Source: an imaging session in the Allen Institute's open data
# The cell that listens to its neighbourhood: a probable feedback circuit in motor cortex, wired to a reward

In the upper layers of one mouse's motor cortex, exciting a few pyramidal neurons did almost nothing to excite the cells around them. Thirteen cells out of 548 stood out as exceptions. They typically answered to most of the stimulated sites in their neighbourhood, and on average they nearly doubled in brightness. As they fired, a second group of bright, continuously active cells dimmed.

One of the thirteen controlled the mouse's water supply that evening. The experimenters had marked it as a putative inhibitory neuron and connected its activity to a motorised reward port. The mouse earned most of its rewards, but the cell grew no more active as the task went on. The bursts that hurried the port in were shared with the other twelve cells, and they came at the end of a build-up in the surrounding network. The likeliest reading is that the mouse had been handed a piece of its own feedback inhibition as a lever.

## The circuit and the experiment

Pyramidal neurons in layer 2/3 excite one another weakly and excite inhibitory interneurons more effectively. Other work distinguishes two return paths. Parvalbumin interneurons can respond to a single pyramidal spike, which has little effect on somatostatin interneurons (Jouhanneau et al., 2018). Somatostatin cells of the Martinotti type respond to bursts instead, because their input synapses strengthen from spike to spike, and they return a delayed inhibition (Berger et al., 2010). They also inhibit other interneurons (Pfeffer et al., 2013), including VIP cells, which inhibit them back.

The mouse was a ten-month-old female in her nineteenth session. Neurons 170 µm deep in primary motor cortex were imaged 58 times a second. A virus supplied a calcium indicator to neurons of all kinds, while the light-gated channel ChRmine was genetically directed to excitatory cells. No marker identified interneurons, so every cell type named below is an inference.

The session began and ended with 20 minutes of mapping. About once a second, a laser lit one of 50 sites for 82 ms, each aimed at a presumed pyramidal cell. Forty-nine sites were usable, with about 39 repeats each. Between the two maps came four minutes of rest and 90 trials of a brain-computer interface task. After a tone, the fluorescence of one "conditioned" cell set the speed of the port, which had to come within reach of the tongue in ten seconds. Mice in this task typically raise the conditioned cell's activity within tens of trials (Daie et al., 2026, preprint).

Distances are approximate. The recorded scale would make cell bodies an implausible 28 µm wide, so I have halved it.

## Thirteen cells collect most of the excitation

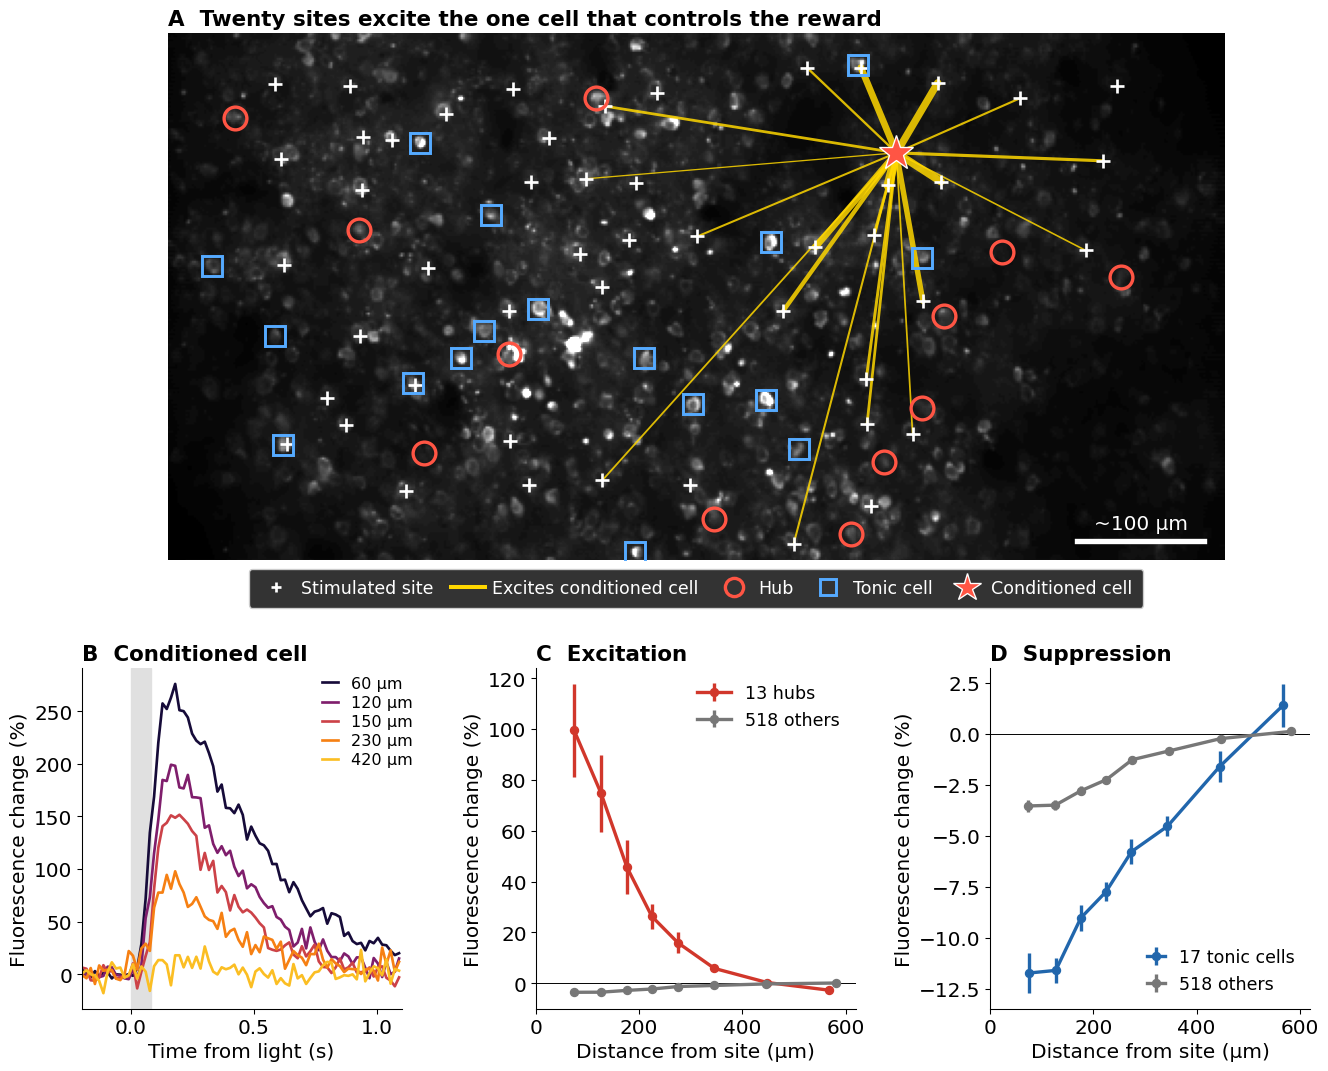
The conditioned cell was excited from 20 of the 49 sites (panel A), and it may have been chosen for that reason. These included all of its 14 nearest sites and one about 350 µm away. One site 65 µm away drove it on 60 of 60 attempts. Five of the eight sites between 40 and 120 µm away each raised its fluorescence to a peak of 210–280%, more than the 190% of its typical natural burst. A single small spot of cortex could therefore drive this cell as hard as behaviour usually did. Responses weakened with distance (panel B), but distance was not everything, since two sites about 100 µm away gave peaks of 220% and 60%.

Twelve other cells behaved in a similar way. I call all thirteen **hubs**, meaning cells excited from at least five sites more than 40 µm away. They were 2.4% of the cells but received 166 of the 198 detectable excitatory effects. The other 535 cells shared the remaining 32, and chance alone produces about 19. Between 40 and 150 µm, a site excited a hub in 80% of pairings but excited an ordinary cell in only 0.4%. The average hub response there was 80%, ranging from about 10% in the weakest hub to about 200% in the strongest. Hub responses fell to about a third with every 110 µm (panel C). The hubs were scattered across the field, and 47 of the 49 sites reached at least one.

This was a stable property of the cells. Of 19 cells that were clearly excited by nearby sites in the first map, 18 were excited again in the second. The tissue immediately around the hubs did not brighten. Stray light is an unlikely cause, because direct activation of ordinary cells fell from 79% within 10 µm of a site to 3% at 30–40 µm.

The probable mechanism is dense convergence of local pyramidal axons onto interneurons. The 80% of pairings is not a connection probability, however. Each spot activated one or two visible cells on average and may have reached more above and below. The size of the visible target's response did not predict the hubs' response from trial to trial (correlation 0.01). The effective stimulus was probably a small cluster of pyramidal cells.

## The rest are suppressed on balance, tonic cells most clearly

For the rest of the population, the net effect of exciting a neighbour was inhibition. Ordinary cells 40–150 µm from a site dimmed by 3.3% on average, and 122 cells, 22% of the field, were suppressed in both maps.

At the extreme of this continuum were 17 cells suppressed from at least five sites. I call them **tonic cells**, because their activity rose and fell continuously instead of coming in isolated events. They were about five times as bright as ordinary cells. Nearby stimulation dimmed them by 11% (panel D), and none was excited from any distant site. Their suppression fell to a third over about 270 µm, so it reached two and a half times as far as hub excitation. That would fit two synaptic steps, each adding its own spread, although a limit on how far a cell can dim would also flatten the curve. Suppression vanished for the farthest sites and was barely present in the surrounding tissue, which argues against a detector artefact.

Three tonic cells happened to lie directly under a laser spot. Two of them dimmed even then, and the third brightened by only 29%, against about 150% for ordinary cells in that position. Tonic cells may therefore lack the light-gated channel, as interneurons should, though a fifth of ordinary cells under a spot also failed to respond. Parvalbumin or VIP cells would both fit. Their prominence may partly reflect visibility, since calcium imaging can only reveal inhibition in a cell that is already firing.

## Hubs answer late, and suppression comes with them

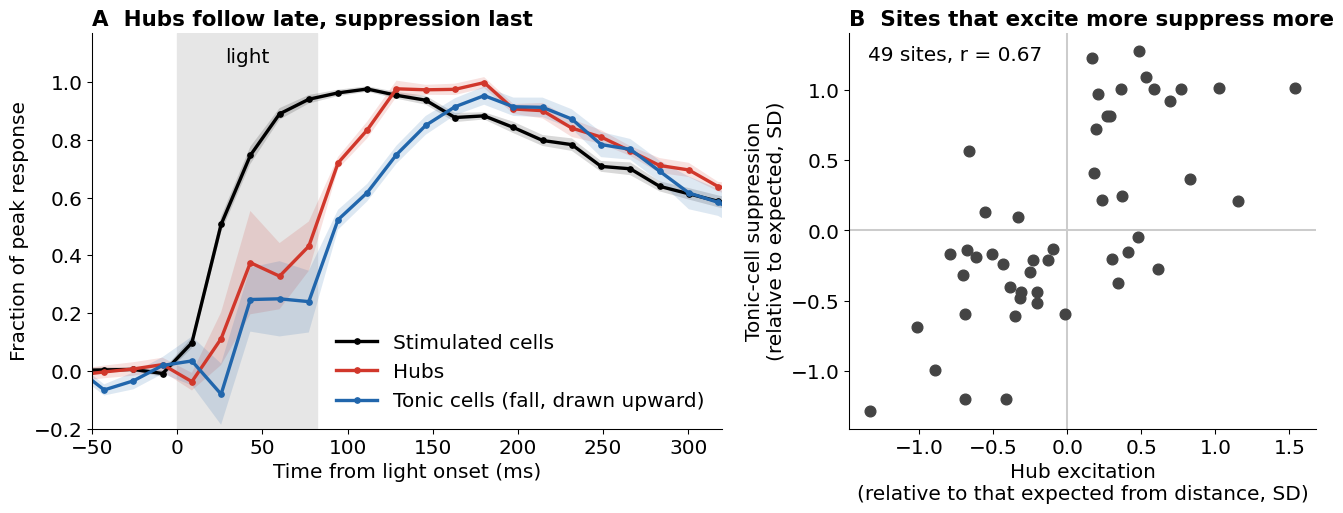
The directly lit cells reached half of their response about 25 ms after light onset. Hubs took about 75 ms and tonic cells about 90 ms (panel A). Laser light contaminates the first 82 ms, but the order holds in the first clean image afterwards. By then the lit cells had completed 97% of their response, hubs 72% and tonic cells 51%. Suppression was deepest at about 180 ms and had faded within a second.

The hubs' lag of 50 ms is much longer than one synaptic delay. It suggests that they need several presynaptic spikes before they fire, which is the known behaviour of somatostatin cells. Slower calcium signals in these cells could contribute too. The further gap to the tonic cells is only one image, and calcium signals fall more slowly than they rise, so it does not show that the hubs acted first.

Excitation and suppression were also linked in size. Sites that drove hubs more than their distance predicted also suppressed tonic cells more (correlation 0.67, panel B). The link held at 0.49–0.58 when the two effects came from different maps. On repeats of a single site, a larger hub response went with slightly deeper suppression (correlation 0.14). These results fit a chain from pyramidal cells to hubs to everyone else. They do not prove it, because a strong pyramidal volley could also recruit other inhibitory cells in parallel.

## The conditioned cell did not become more active

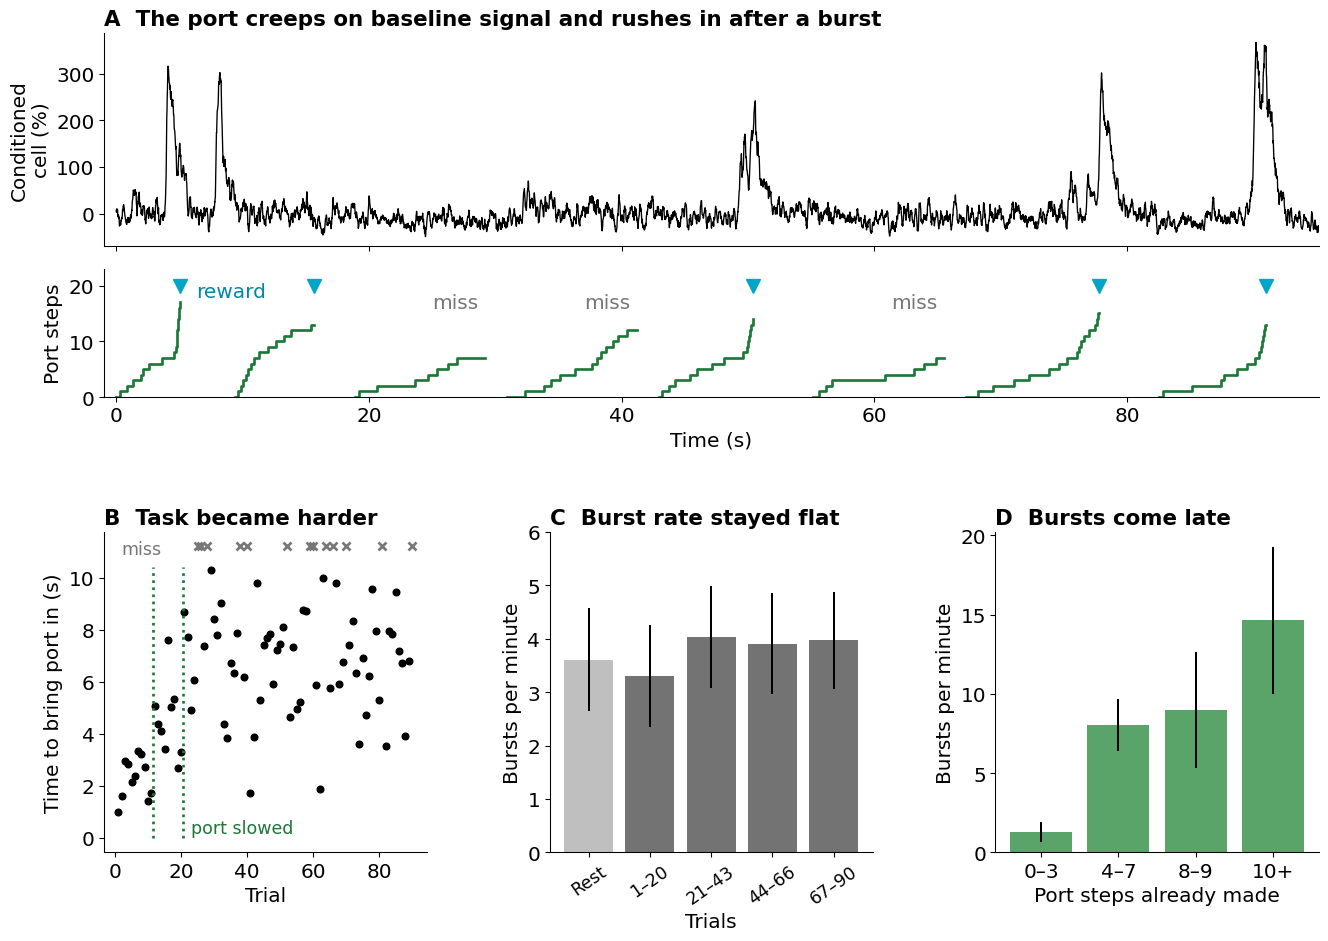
The mouse was rewarded on 77 of 90 trials, yet it appeared to get worse. The median time to bring the port in rose from 2.4 s in the first 11 trials to about 7 s after trial 20 (panel B). The cause lay in the apparatus. At the same baseline level of fluorescence, the port made 5.9 steps per second at first, 2.2 in trials 12–20 and about 1.3 thereafter. The task had evidently been made harder twice.

The cell did not compensate. It produced 66 bursts, defined as rises of at least 90%, which typically lasted 1.7 s. Their rate was 3.6 per minute at rest, 3.3 in the first 20 trials and 3.9–4.0 for the remainder (panel C). Its mean activity during trials showed no upward trend. The mouse won 29 of the first 35 hard trials and 28 of the last 35.

Baseline signal did much of the work. In the hard trials it produced three-quarters of the port's steps, as a slow creep (panel A). A burst raised the speed more than sixfold, and one preceded 42 of the 57 rewards in those trials. Success near 80% may have left little pressure to learn. Mice have been trained on interfaces driven by interneurons (Mitani et al., 2018), so these 17 minutes do not show that such a cell cannot be trained.

## Bursts come when the port is already on its way

The task shaped when the bursts occurred. A burst just after the tone would have paid soonest, but the conditioned cell did not respond to the tone, and only three cells in the field changed detectably at trial start. While the port was within its first three steps, out of about 13, the cell burst about once a minute. Once the port had made four steps, it burst 9.2 times a minute (panel D). The quiet start is partly built in, because in the published protocol the trial after a reward waits for the cell to fall quiet. Even so, port position predicted bursts after allowing for elapsed time (p = 0.005), while elapsed time added nothing to position.

By the last second before reward, a moment that the bursts themselves helped to set, 51% of cells were above their usual level and 22% below it. In the published apparatus, a pole on the port lets the whiskers feel its approach. My guess is that this experienced mouse senses the port coming and makes some movement, which engages motor cortex, recruits the hubs and completes the trial. Body movements were not available to test this. Port position also reflects the cell's own recent activity, so a slow internal build-up could give the same pattern.

The movement could be licking itself. The tongue typically touched the port about a second after a burst began, but only contact was recorded, and none ever occurred before the tenth step. Most bursts began before that, when licks at the air would have gone unseen.

## Natural bursts partly echo the circuit found with light

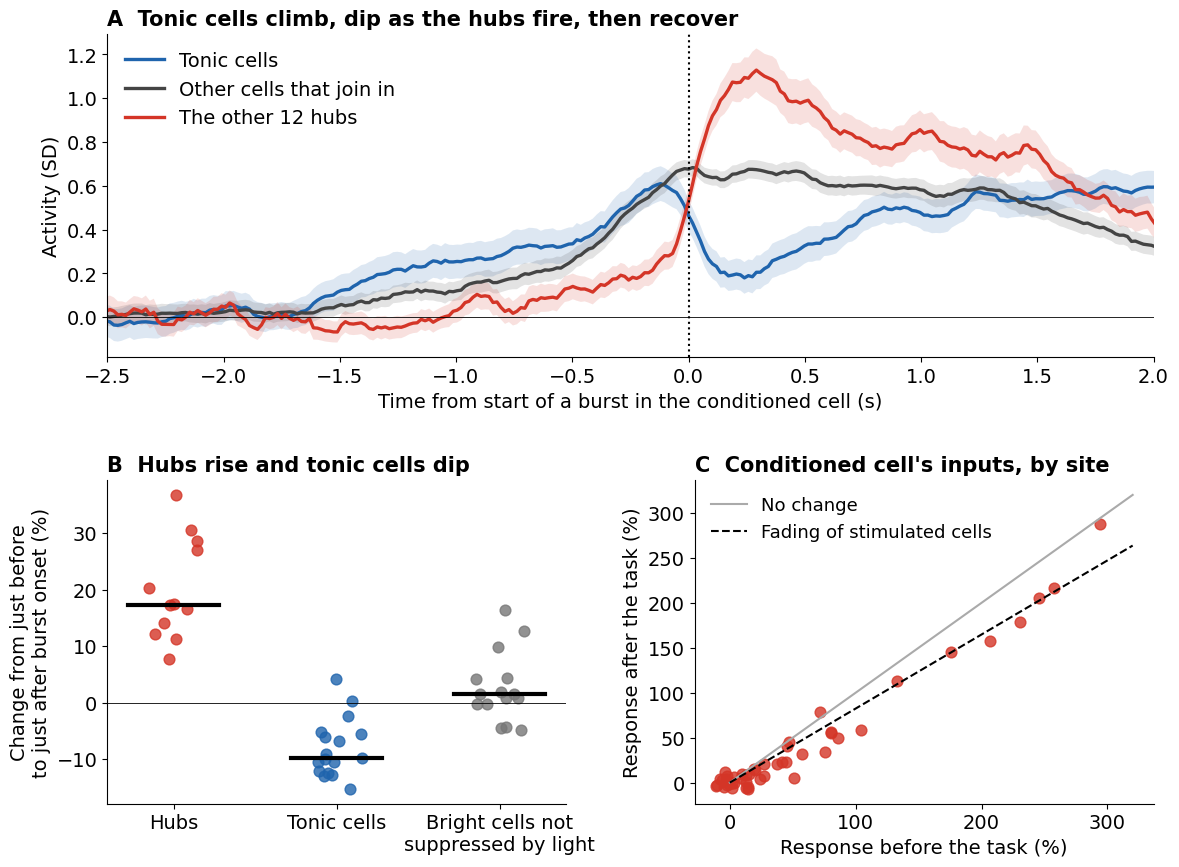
The conditioned cell did not burst alone. Averaged over its bursts, all twelve other hubs rose with it, although they lay 110–520 µm away. Their median correlation with it was 0.55 at rest and 0.39 in the task, against 0.03 for ordinary cells. At rest, its five closest partners in the whole field were all hubs. Responses to light had thus picked out a group that also acts together when left alone.

The average burst in the task unfolded in three stages (panel A). Tonic cells began climbing more than a second ahead and were halfway up about 0.8 s before the burst. A group of about 117 ordinary cells, presumably mostly pyramidal, was halfway up 0.3–0.4 s before it. The hubs rose little through this build-up and then jumped together within about 0.2 s. At that moment the ordinary cells stopped climbing and the tonic cells dipped. Single bursts were less orderly. The ordinary cells led the hubs in 83% of them, but the full sequence appeared in only half.

The dip occurred in about three-quarters of bursts and in 15 of 17 tonic cells, with a median size of 10% (panel B). Brain movement is a poor explanation, because other bright cells that light had not suppressed rose by less than 2%. The pattern extended to the 518 ordinary cells, where those more suppressed by light also tended to fall more at burst onset (correlation 0.34).

This looks like feedback inhibition with a threshold. On that reading, excitation accumulates until the hubs ignite, and they then cap it. If the tonic cells are VIP cells, their early climb might hold the hubs down and let pyramidal activity grow until the balance flips. Models of mutual inhibition between these two types can switch in this way (Hertäg and Sprekeler, 2019), but that assignment is speculation.

Three results limit the picture. First, the dip only interrupted a rise. Tonic cells stayed above their earlier baseline and had largely recovered within a second, while the hubs were still active. Over the whole task they were weakly positively correlated with the conditioned cell (0.13), so the two groups probably share a drive. Second, the dip was not reliable across the 14 bursts at rest. Third, the stimulated cells at the sites that drove the conditioned cell were not correlated with it during the task (median −0.04). The map shows which places can drive a hub, and it does not identify the cells that do so in behaviour. Natural bursts may draw on many other local cells, or on input from outside the field that reaches all the hubs at once.

## The inputs kept their pattern over seconds and over the hour

Hubs did not tire from one stimulus to the next. In the seven most widely driven hubs, a response was within a few percent of its usual size when another effective stimulus had come one or two seconds earlier, allowing for the fluorescence left over from it.

The task left the conditioned cell's inputs largely as it found them. Its responses to the sites before and after correlated at 0.98 (panel C above). They shrank by 24% overall, but the directly lit cells also faded, by about 15%, and the other hubs by a median of 14% (range 2–55%). The decline had begun before the task started. Gradual loss of channel or indicator signal, perhaps with falling arousal, probably explains most of it. Individual sites varied somewhat more than noise predicts, so small specific changes remain possible.

Daie and colleagues found that local connectivity changes when mice learn this task. Here the cell's activity did not grow, and its inputs showed no overall strengthening. What one session in one mouse does show is how unevenly this cortex distributes excitation. A few percent of cells receive most of the detectable excitation from local firing. When they respond, to a laser or in the task, their most active neighbours are briefly turned down.

